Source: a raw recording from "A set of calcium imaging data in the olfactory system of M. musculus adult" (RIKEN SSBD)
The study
In vivo two-photon GCaMP imaging of sensory neurons, their axon terminals in glomeruli, and mitral/tufted cells, comparing nasal airflow conditions and odors at several dilutions.

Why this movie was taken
It is one recording of many, not chosen for what it shows, and may be uneventful. It films mitral/tufted cells (dendrites in glomeruli, inferred) with amyl acetate 1:10000 and continuous airflow (odor, dilution and airflow inferred from file labels); a companion used periodic artificial sniffs. The odor itself may be pulsed. Both panels show the same 509 x 24 µm strip, 0.66 µm per pixel. Top, gray: GCaMP fluorescence (variant not recorded), brighter when calcium rises, lightly smoothed. Bottom: dF/F against the mean of 41-46 s, 4 µm blur, offset not subtracted; black no change, red +30%, yellow +80%, white +150% or more, blue -25%, cyan -50%. 188 frames, 0.106 s apart, each the mean of 3 scans, cover 41.0-60.8 s of a 315 s recording. Stimulus times are not recorded; first odor onset near 48 s (of six presentations) is inferred from other sampled trials. No motion or bleaching correction; no breathing trace.

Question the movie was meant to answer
Does fluorescence in this strip change around the inferred odor time under continuous airflow, and if so where, when and with what time course?

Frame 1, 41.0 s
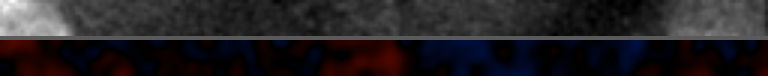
Mitral and tufted cells are the olfactory bulb's output neurons. Each typically sends one apical dendrite into a single glomerulus, where it branches into a tuft and receives glutamate from sensory axons that all express the same odorant receptor. Periglomerular and short-axon cells shape that input, so a glomerulus's tufts can be excited or suppressed by an odor. GCaMP in the tufts reports calcium entering through voltage-gated channels and NMDA receptors. Sensory neurons also respond to airflow itself, and breathing normally delivers odor in pulses. Continuous flow should remove much of that rhythm, so the experiment asks what dilute amyl acetate evokes without it.

The strip is probably at rest, about 7 s before the inferred first odor. One end holds the strongest resting fluorescence, with a sharp edge that suggests part of a glomerular tuft. The other end holds a dimmer, broader patch beyond a dark gap, perhaps a second glomerulus or neuropil. Brightness here mixes GCaMP expression, dendrite density and resting calcium, so it does not rank activity. Against the baseline, which includes this frame, weak rises and dips are scattered along the strip. They could be spontaneous fluctuations, slight tissue movement or photon noise, and one frame cannot separate these.

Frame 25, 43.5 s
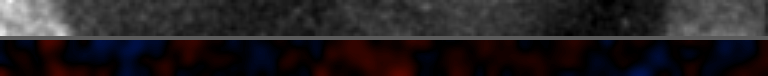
The tufts stay near their resting calcium level, and the strip shows no sustained response over these 2.5 s. In the brightest tuft, GCaMP dips about 12% at 41.2 s, rises about 7% at 43.1-43.2 s and is back near baseline by 43.5 s. The dimmer patch beyond the dark gap only flickers by a few percent. The stretch midway along the strip rises about 8% at 41.6 s and 4-5% at 41.0 and 43.5 s, but sits below baseline from 42.6 to 43.0 s, so it is not a steadily active site.

Mitral and tufted cells do fire spontaneously, and ongoing airflow could add weak sensory input, so some of this may be real calcium. The brightest tuft brightens and dims over its whole visible area, which independent photon noise would not do. A slight change of focus could, and reversals within about 0.4 s are fast for many GCaMP variants. The neighbouring tissue does not consistently follow or oppose it, so sideways movement gains no support. This flicker sets the level an odor response must exceed.

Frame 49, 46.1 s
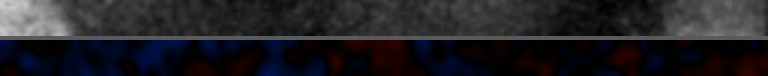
The bright tuft fluctuates as a unit and makes its largest rise so far, but it shows no sustained response about 2 s before the inferred odor. Its GCaMP signal climbs from about -8% at 43.4 s to +15% at 43.8 s and is back at baseline 0.1 s later. It then dips about 8% at 44.0 s and 12% at 44.6 s, recovers to +7% at 45.2 s, dips about 8% at 45.6-45.8 s and ends near baseline. The intervals are uneven, so no steady rhythm stands out.

The dim tissue beside the tuft matches it only briefly, at 44.4 s, and the far patch stays within about 4% of rest. The tuft's edge holds its place to within about 1 µm, although a change of focus remains possible. In the companion recording, this tuft brightens and dims with the 0.6 s artificial sniffs even before odor. Airflow can therefore probably drive it, and sensory neurons are known to sense airflow pressure [PMC8007577]. Irregular residual airflow or synchronized spontaneous firing of sister mitral/tufted cells could produce these swings, and without a breathing trace they cannot be separated. An odor response should outlast them or clearly exceed about 15%.

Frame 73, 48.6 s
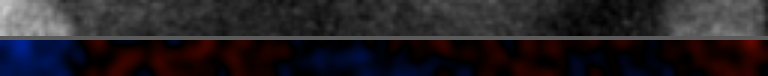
The far patch makes its first rise above its own flicker, while the bright tuft keeps swinging without holding a raised level. The far patch's GCaMP signal climbs from about +4% at 48.3 s to +12% at 48.4 s, eases to +8% at 48.5 s and is nearly gone by 48.6 s. Both halves of the patch rise equally and the dark gap does not, so its mitral/tufted tufts probably received a weak shared input for about 0.2 s. The rise follows the uncertain 48 s onset closely enough to be a first trace of odor, but a spontaneous or airflow-driven burst fits as well.

The bright tuft makes its deepest dip so far, about -18% at 46.7 s, and rebounds to +12% at 46.9-47.0 s. It then swings between about -5% and +9% until 48.4 s and falls to -9% at 48.6 s. Bursts of spontaneous or airflow-driven firing, or changes in focus, could produce this. The tissue beside it changes by only a few percent. A focal rise of about 9% midway along the strip coincides with the rebound at 46.9 s and is gone 0.1 s later, too brief to call a response.

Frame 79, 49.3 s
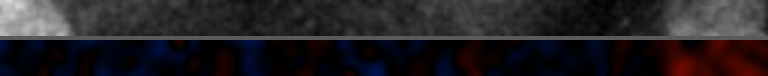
The far patch may be starting to respond. Its GCaMP signal sits about 3% below baseline at 49.2 s, then rises to about +7% across the patch at 49.3 s. The rise stops at the border with the dark gap, which favours a separate glomerulus whose mitral/tufted tufts share input. Dilute amyl acetate reaching its sensory axons could depolarize those tufts and let calcium in, and the timing fits the uncertain odor onset. Still, this is one frame, and the rise is smaller than the brief +12% at 48.4 s, which died away. A spontaneous burst or a focus shift remains possible until it persists or grows.

The bright tuft shows no comparable excitation. It recovers from its dip by 48.8 s, dips 10-12% as a unit again at 49.0-49.2 s, and is back at baseline at 49.3 s. These dips resemble its earlier irregular swings, so spontaneous or airflow-driven firing explains them as well as it did before.

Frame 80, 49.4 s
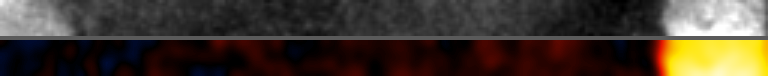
The far patch is now clearly responding: its mitral/tufted tufts take up calcium together, so 49.3 s was probably the foot of this rise. GCaMP climbs from about +7% to roughly +90-110% in about 0.1 s, far above the earlier flicker. The patch fills almost uniformly and stops sharply at the dark gap, as expected if sister tufts in one glomerulus share receptor-specific input. A focus shift is now unlikely, because the bright tuft stays at baseline.

Amyl acetate probably drives glutamate release from this glomerulus's sensory axons. In slice work, sensory axons excite external tufted cells, which in turn excite mitral cells, and recurrent excitation synchronizes the excitatory cells of one glomerulus but not of different glomeruli [PMC6709216]. That could explain both the steep rise and its confinement.

The tissue between the two glomeruli rises by only 2-4%, close to its flicker, so there is no clear spread.

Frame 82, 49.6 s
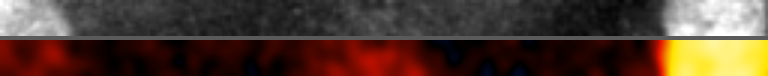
The far glomerulus's response peaks and begins to decline: its tufts' calcium signal averages about +140% at 49.5 s, with nearly half the patch at or above +150%, then falls back to roughly +105% at 49.6 s. The drive is therefore probably a brief, synchronized burst of glutamate input and tuft firing. Feedback inhibition from periglomerular cells could cut it short, as known from other work. The fall is quick and needs a fast indicator, but the border with the dark gap stays put, so movement is not needed to explain it.

A stretch of dim tissue midway along the strip, about 60 µm wide, rises by about 12% and then 16%, beyond anything it did before. In the companion recording with periodic sniffs, the same stretch brightens strongly between the same borders when its far glomerulus responds. It is therefore probably a third glomerulus, perhaps partly out of focus, whose tufts receive weaker odor input. Because the detector offset is left in, dF/F understates the change in tissue this dim. The resting-bright tuft rises by about 10-13% in the same frames, still within its earlier swings.

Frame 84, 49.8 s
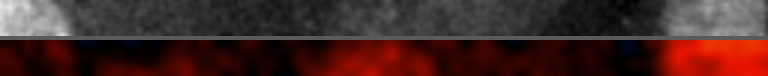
The far glomerulus ends its burst almost as fast as it began. Its tufts' GCaMP signal falls from about +105% at 49.6 s to roughly +60% at 49.7 s and +30% at 49.8 s. The fall is smooth and patch-wide, with the border fixed, so movement is not needed to explain it. Calcium is probably being pumped out and buffered after tuft firing drops sharply, and the indicator must be fast. Feedback inhibition onto tufts and axon terminals could end the burst, as could a brief odor pulse or residual airflow rhythm. Recurrence at a breathing-like interval would favour the last.

The stretch midway along the strip reaches about +18% at 49.7 s and keeps +15% at 49.8 s while the far glomerulus fades. Its later peak and slower decline argue against signal spilling over from that glomerulus and fit a separate glomerulus with weaker, later input. The resting-bright tuft rises to about +18% at 49.7 s, just beyond its largest earlier swing, then falls to +6%. A weak odor response there is possible, but one such frame does not establish it.

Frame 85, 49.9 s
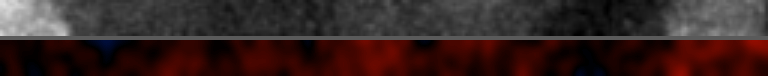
The far glomerulus has nearly completed its burst: its tufts' GCaMP signal falls from about +30% to roughly +10%, with parts almost at baseline, about 0.6 s after the rise began. From the peak, the signal loses a third to two thirds of what remains in each frame, as calcium clearance would do once tuft firing has dropped and stays low. GCaMP binds calcium cooperatively, which could hasten the last part of the fall. Inhibition pulling the tufts toward below-rest activity is another possibility, and would show as a dip below baseline.

The stretch midway along the strip also fades, from about +15% to +10%, but more slowly than the far glomerulus, so its tufts still seem to follow their own time course. The rest of the intervening tissue is raised by about 5-6%, small but above its usual flicker. Scattered or out-of-focus light from responding tufts could add such a haze, as could weak activity in dendrites and interneuron-contacting processes between glomeruli. The resting-bright tuft is back near baseline. A second burst would help show whether the input is rhythmic.

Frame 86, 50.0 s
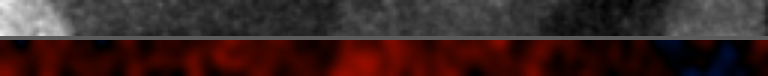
The far glomerulus's burst is over: its tufts' GCaMP signal drops from about +10% to baseline, and slightly below it in patches, about 0.7 s after the rise began. Firing has probably fallen to its resting rate or lower while pumps cleared the remaining calcium. The shallow dip is what periglomerular inhibition, or an after-hyperpolarization following the burst, could produce, but it is no larger than the pre-odor flicker and one frame cannot establish it. The absence of a lingering tail again points to a fast indicator and a drive that stopped abruptly.

The stretch midway along the strip stays raised at about +13% while the far glomerulus reaches its minimum, so it is neither spillover from that glomerulus nor on the same clock. The tissue to either side of it is also up by about 7-8%, more than in any frame before the burst. Weak, widespread activity in surrounding dendrites could cause this, as could light scattered from tufts outside the plane or a slight focus change. The resting-bright tuft is about 7% above baseline, within its usual swings.

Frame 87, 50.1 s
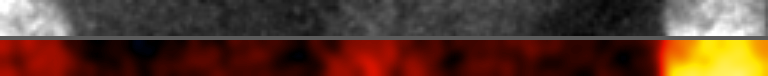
The far glomerulus fires a second burst: its tufts' GCaMP signal leaps from baseline or slightly below to about +65-90% within one frame, again filling the patch up to its fixed border. Any inhibition at 50.0 s was therefore too weak or brief to stop sister mitral/tufted cells from being recruited together. The steep rises are about 0.74 s apart, which favours a repeating drive over a single brief odor pulse. Residual breathing may still modulate odor delivery or sensory neurons despite continuous airflow. Alternatively, steady input could trigger the spontaneous rhythmic bursting described in external tufted cells [PMC5776129]; one interval without a breathing trace cannot decide.

The resting-bright tuft rises to about +19% in the same frame, and it also reached +18% during the first burst, 0.3 s after that burst's steep rise. A weak odor-locked response there is becoming more likely. The stretch midway along the strip rises from about +13% to +18%, consistent with weak input to tufts of its own.

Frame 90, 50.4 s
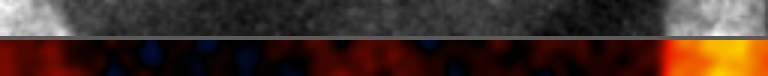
The far glomerulus's second burst peaks and starts to fade about 0.74 s after the first peak. Its tufts' GCaMP signal reaches +150% or more across about two thirds of the patch at 50.2 s, then falls to roughly +110% at 50.3 s and +60% at 50.4 s. The first burst passed through almost the same values, and both peaks reach the top of the scale, so the two cannot be ranked. Transmitter release and tuft excitability have at least not run down visibly. Calcium is probably being cleared again after firing drops. The matching shape strengthens the case for a repeated drive, whether from airflow or from intrinsic bursting of tufted cells.

The stretch midway along the strip climbs to about +22% at 50.2 s, its highest yet, and falls to +8% by 50.4 s. It has now brightened around both bursts, which supports a weak odor response in a separate glomerulus. The resting-bright tuft holds about +19% at 50.2 s and eases to +11-12%. It has stayed above baseline since 49.5 s, longer than in any pre-odor swing and with higher peaks, so a weak odor response here is now probable.

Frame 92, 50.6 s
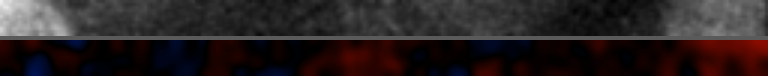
The far glomerulus ends its second burst on nearly the same course as the first: its tufts' GCaMP signal falls from about +60% to roughly +27% at 50.5 s and +7% at 50.6 s, close to its level at 49.9 s. Tuft firing probably stops as sharply as before, and calcium clearance is not overloaded by a second burst. Tufts near the dark gap are closest to baseline, while those deeper in the patch stay about 10% raised, perhaps because their peak was higher. If the rhythm holds, a third steep rise should come near 50.8-50.9 s.

The stretch midway along the strip stays near +8-9% through 50.5 s and eases to +5% at 50.6 s, so its weak response is ending with the second burst. The resting-bright tuft holds about +12% at 50.5 s, then drops to baseline within one frame. Its raised period lasted about 1.1 s and covered both bursts, with a near return to baseline between them. That pattern fits weak input from the same odor, added to the swings it already showed at rest.

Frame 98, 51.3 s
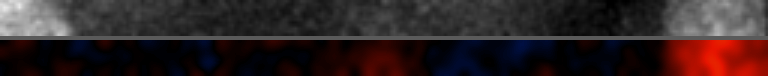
The far glomerulus misses the sharp third burst I predicted and instead takes up calcium gradually. Its tufts sit at baseline at 50.7 and 50.8 s, then GCaMP climbs to about +10% at 51.0 s, +18% at 51.2 s and +24% at 51.3 s, stopping again at the dark gap. The strict rhythm of the two bursts therefore weakens, though irregular breathing or intrinsic bursting remains possible. The ramp probably reflects asynchronous or weaker recruitment of sister mitral/tufted cells, perhaps because inhibition or transmitter depletion follows two strong bursts, or odor input is falling. It could also be a slow foot of another burst.

The resting-bright tuft dips about 8% at 50.7 s, rises to +7-8% from 51.0 to 51.2 s and returns to baseline while the far glomerulus keeps climbing, so the two do not share one time course. The midway stretch stays within about 5% of baseline and does not join the ramp, so whatever drives it is largely confined to the far glomerulus.

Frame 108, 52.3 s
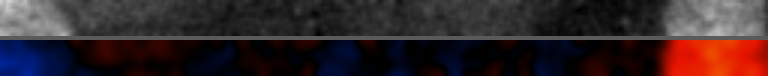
The far glomerulus settles into sustained, moderate activity instead of a third burst. Its tufts' GCaMP signal creeps from about +26% at 51.5 s to +32% by 51.8 s, then holds at +30-34% through 52.3 s across the patch, still bounded by the dark gap. The 51.3 s ramp was therefore not the foot of another steep burst. Because this indicator fell to baseline within about 0.6 s after each burst, the plateau needs continuing calcium entry, probably from asynchronous, tonic firing of sister mitral/tufted cells. Steady odor delivery by continuous airflow, with sensory adaptation and periglomerular inhibition restraining the cells, could produce this shift. Weaker odor input after a pulse is also possible.

The resting-bright tuft is at or below baseline in most frames, dipping about 13% at 51.5 s and 10% at 52.3 s but rising weakly at 52.1 s. Lateral inhibition could bias it downward, yet the reversals resemble its pre-odor swings. The midway stretch stays within a few percent of baseline, so it does not share the plateau.

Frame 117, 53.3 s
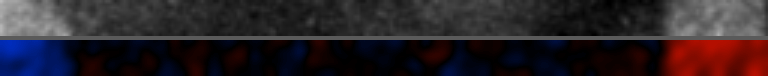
The far glomerulus's sustained activity is slowly waning rather than stopping: its tufts' GCaMP signal eases from about +33% at 52.4 s to roughly +20% by 53.1-53.3 s, patch-wide and still bounded by the dark gap. After each burst, the signal cleared to baseline within about half a second, so this gentler slope cannot be clearance alone. Mitral/tufted firing is probably declining gradually while calcium still enters, through receptor adaptation, transmitter depletion, periglomerular inhibition or fading odor. No burst rides on the decline, so any breathing modulation is now weak.

The resting-bright tuft stays about 4-13% below baseline in every frame of this interval. Before the odor, it also spent more than a second at or below baseline, from 45.5 to 46.8 s, and dipped more deeply, so its low level does not by itself show suppression. Interglomerular inhibition of spontaneous firing remains possible, although strong lateral inhibition onto mitral and tufted cells was found to be scarce in other work [PMC6367436]. Focus drift or bleaching could also lower it; recovery after the odor would favour inhibition. The midway stretch only flickers.

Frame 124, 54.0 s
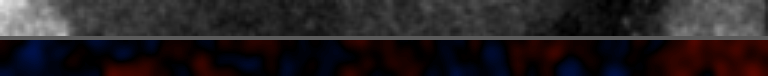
The far glomerulus's sustained activity is running down: its tufts' GCaMP signal holds near +20% through 53.6 s, eases to about +15% by 53.7-53.9 s, then falls to roughly +6% at 54.0 s. Tonic mitral/tufted firing has probably dropped as odor input fades or adapts, or inhibition catches up. The last step is quick enough for calcium clearance after firing falls, but it is a single frame.

The resting-bright tuft meanwhile dips to about -16% at 53.6 s and recovers to within 3% of baseline by 53.8-54.0 s. This reversal argues against bleaching as the main cause of its low level. Recovery as its neighbour's activity wanes fits release from interglomerular inhibition, though focus drifting back, or its usual swings, could do the same.

The dim tissue between them stays within its flicker, with a dip of only 2-5% at 53.7 s, so nothing there speaks for local inhibition.

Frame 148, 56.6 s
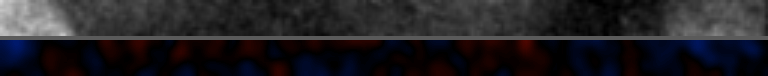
The far glomerulus ends its sustained activity during this interval. Its tufts' GCaMP signal rebounds to about +13% at 54.3 s, so the drop at 54.0 s was a fluctuation and not the end. The signal then eases to about +6% by 55.1-55.4 s and reaches baseline by 55.6 s, after which it only wavers between about -5% and +4%. Mitral/tufted firing has probably returned to rest as odor input stopped or adapted. No consistent undershoot follows, so there is no sign of lasting inhibition in this glomerulus.

The resting-bright tuft returns to baseline at 54.2-54.5 s, while its neighbour is still active, then stays about 5-13% below baseline from 54.7 s onward. It recovers only briefly, at 55.8-55.9 s, and again partly by 56.6 s. This mismatch weakens my idea that its recovery reflected release from inhibition by the far glomerulus. Spontaneous swings about a slightly lower level, odor-driven inhibition from elsewhere or focus drift could each explain it. The intervening tissue only flickers.

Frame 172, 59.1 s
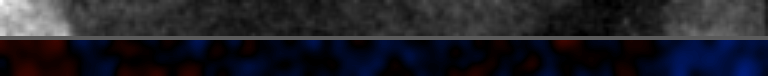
Both glomeruli are back near rest, and neither shows a new odor response. The far glomerulus wavers by a few percent around baseline until 57.9 s, with a 5% dip at 57.3 s. It then dips about 5-6% at 58.3-58.5 s, recovers at 58.6-58.7 s and dips about 8% at 59.1 s. These changes are small beside its bursts, and could be slow focus drift, slight bleaching or a small fall in resting calcium.

The resting-bright tuft is about 6-8% below baseline from 56.8 to 57.1 s, sits at baseline from 57.2 to 58.4 s, dips 7-10% from 58.5 to 58.9 s and is about 3% above baseline at 59.1 s. A dip so long after the far glomerulus fell silent weakens my case for odor-driven suppression. The two glomeruli do not shift consistently in opposite or matching directions, so these frames favour neither reciprocal inhibition nor a simple tilt of the tissue. Independent spontaneous or airflow-driven firing is the simpler reading. The intervening tissue only flickers.

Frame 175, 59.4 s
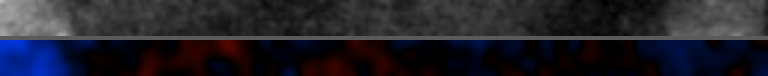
The resting-bright tuft loses fluorescence smoothly over 0.3 s, while no new odor response appears in either glomerulus. Its GCaMP signal falls from about +3% at 59.1 s to roughly -3%, -9% and finally -17%, among its deepest dips so far. Because the fall is stepwise and tuft-wide, photon noise is an unlikely cause. If the tuft's mitral/tufted cells fire in spontaneous or airflow-driven bursts, this could be calcium clearing during a pause, since the baseline averages over such swings. The tuft's edge stays put, which argues against sideways movement but not a breathing-related focus shift. The intervening tissue changes by only 1-2%, so such a shift would have to spare it.

The far glomerulus stays about 3-5% below baseline and does not brighten as the other tuft darkens. That argues against both reciprocal inhibition and a simple tilt as the cause of this dip.

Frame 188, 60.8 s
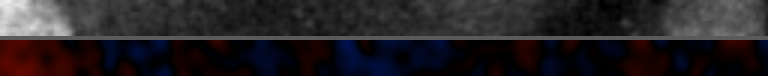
The resting-bright tuft keeps swinging around its resting calcium level, and neither glomerulus shows a new odor response as the movie ends. Its GCaMP signal rebounds from about -17% to -3% by 59.6 s, sinks unevenly to about -15% by 60.5 s, then jumps from -13% to +5-8% within 0.2 s at 60.7-60.8 s. Quick rises between slower, uneven declines could be spontaneous or airflow-driven bursts in its mitral/tufted cells, followed by calcium clearance. Breathing-related focus shifts remain possible, since weak dips reach much of the strip at 59.8 and 60.4 s. Because similar swings occur before and long after the response, they do not show odor-driven suppression.

The far glomerulus stays about 2-7% low through 60.6 s and is near baseline at 60.8 s, which argues against lasting bleaching. It gave the strongest probable odor response here: two bursts, then tonic activity that ended by about 55.6 s. The midway stretch and, less certainly, the resting-bright tuft rose weakly around the two bursts only. Without stimulus times or repeats, the link to amyl acetate remains inferred.

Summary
Mitral/tufted cells extend apical dendrites into glomeruli, where sensory axons excite them and local interneurons restrain them. GCaMP reports the calcium that enters as their tufts depolarize. Until 48.3 s the far glomerulus stayed near rest while the resting-bright tuft swung irregularly between about -18% and +15%. The far glomerulus rose briefly to +12% at 48.4 s, then from 49.3-49.4 s its tufts took up calcium together, peaked near +140% at 49.5 s and returned to baseline by 50.0 s. A second burst began at 50.1 s, peaked equally high at 50.2 s and cleared by about 50.7 s. Activity then climbed gradually to +30-34% by 51.8-52.3 s, waned to about +20% by 53.3 s and reached baseline by about 55.6 s. Synchronous firing probably gave way to weaker, asynchronous firing, through adaptation, inhibition or fading odor. The stretch midway along the strip, probably a third glomerulus, rose to +18% and +22% around the bursts. The resting-bright tuft stayed raised from 49.5 to 50.5 s, by 12% on average, and afterwards resumed its swings at a slightly lower level.

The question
The movie answers this largely. Fluorescence changes most in the far glomerulus, with a small rise at 48.4 s and a clear one from 49.3 s, about 1.3 s after the inferred onset. Its time course is two steep bursts 0.74 s apart (49.4 and 50.1 s), then a slow rise and plateau from 51.0 s that ends by about 55.6 s. The response stops at the dark gap, and the resting-bright tuft's baseline level at 49.4 s and dip at 53.3 s argue against a uniform brightness artifact. The midway stretch responds weakly but beyond its earlier flicker, and the bright tuft probably does too; neither joins the plateau. The companion with periodic sniffs supports this. Its far glomerulus gives two bursts (48.9-49.0 and 49.7 s) and a slow rise from about 51.2 s, and its midway stretch and bright tuft brighten with the bursts. Amyl acetate as the cause remains inferred: stimulus times are missing, and neither recording includes a no-odor control.

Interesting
1. The far glomerulus bursts twice, then fires tonically, under continuous airflow and periodic sniffs alike. Imposed sniffs are therefore not needed for the sequence. The bursts start about 0.4 s apart in the two recordings, whereas the slow phase starts near 51.0-51.2 s in both; perhaps the slow phase follows a fixed event in odor delivery, such as its end. Residual breathing or tufted-cell bursting could still pace the bursts. Record breathing and odor concentration, compare the other five presentations, and image sensory axon terminals to see whether the input itself pulses.

2. The resting-bright tuft swings as a unit at rest, irregularly here but locked to the 0.6 s sniffs in the companion. Its sensory input is therefore probably airflow-sensitive, as known for sensory neurons [PMC8007577], and continuous flow removes the regular rhythm without silencing the tuft. Tissue movement with each sniff is not excluded. Its low level after 51.4 s is no proof of suppression, since equal dips precede the odor. Add a calcium-insensitive red marker, stop the airflow, or block glutamate receptors.

3. The midway stretch brightens weakly around both bursts and outlasts the first. In the companion it reaches about +45% between the same borders, roughly 60 µm apart, which favours a dim third glomerulus over drift. Whether it lies partly out of focus is open. Imaging several depths and averaging repeated odor and blank trials would test this.

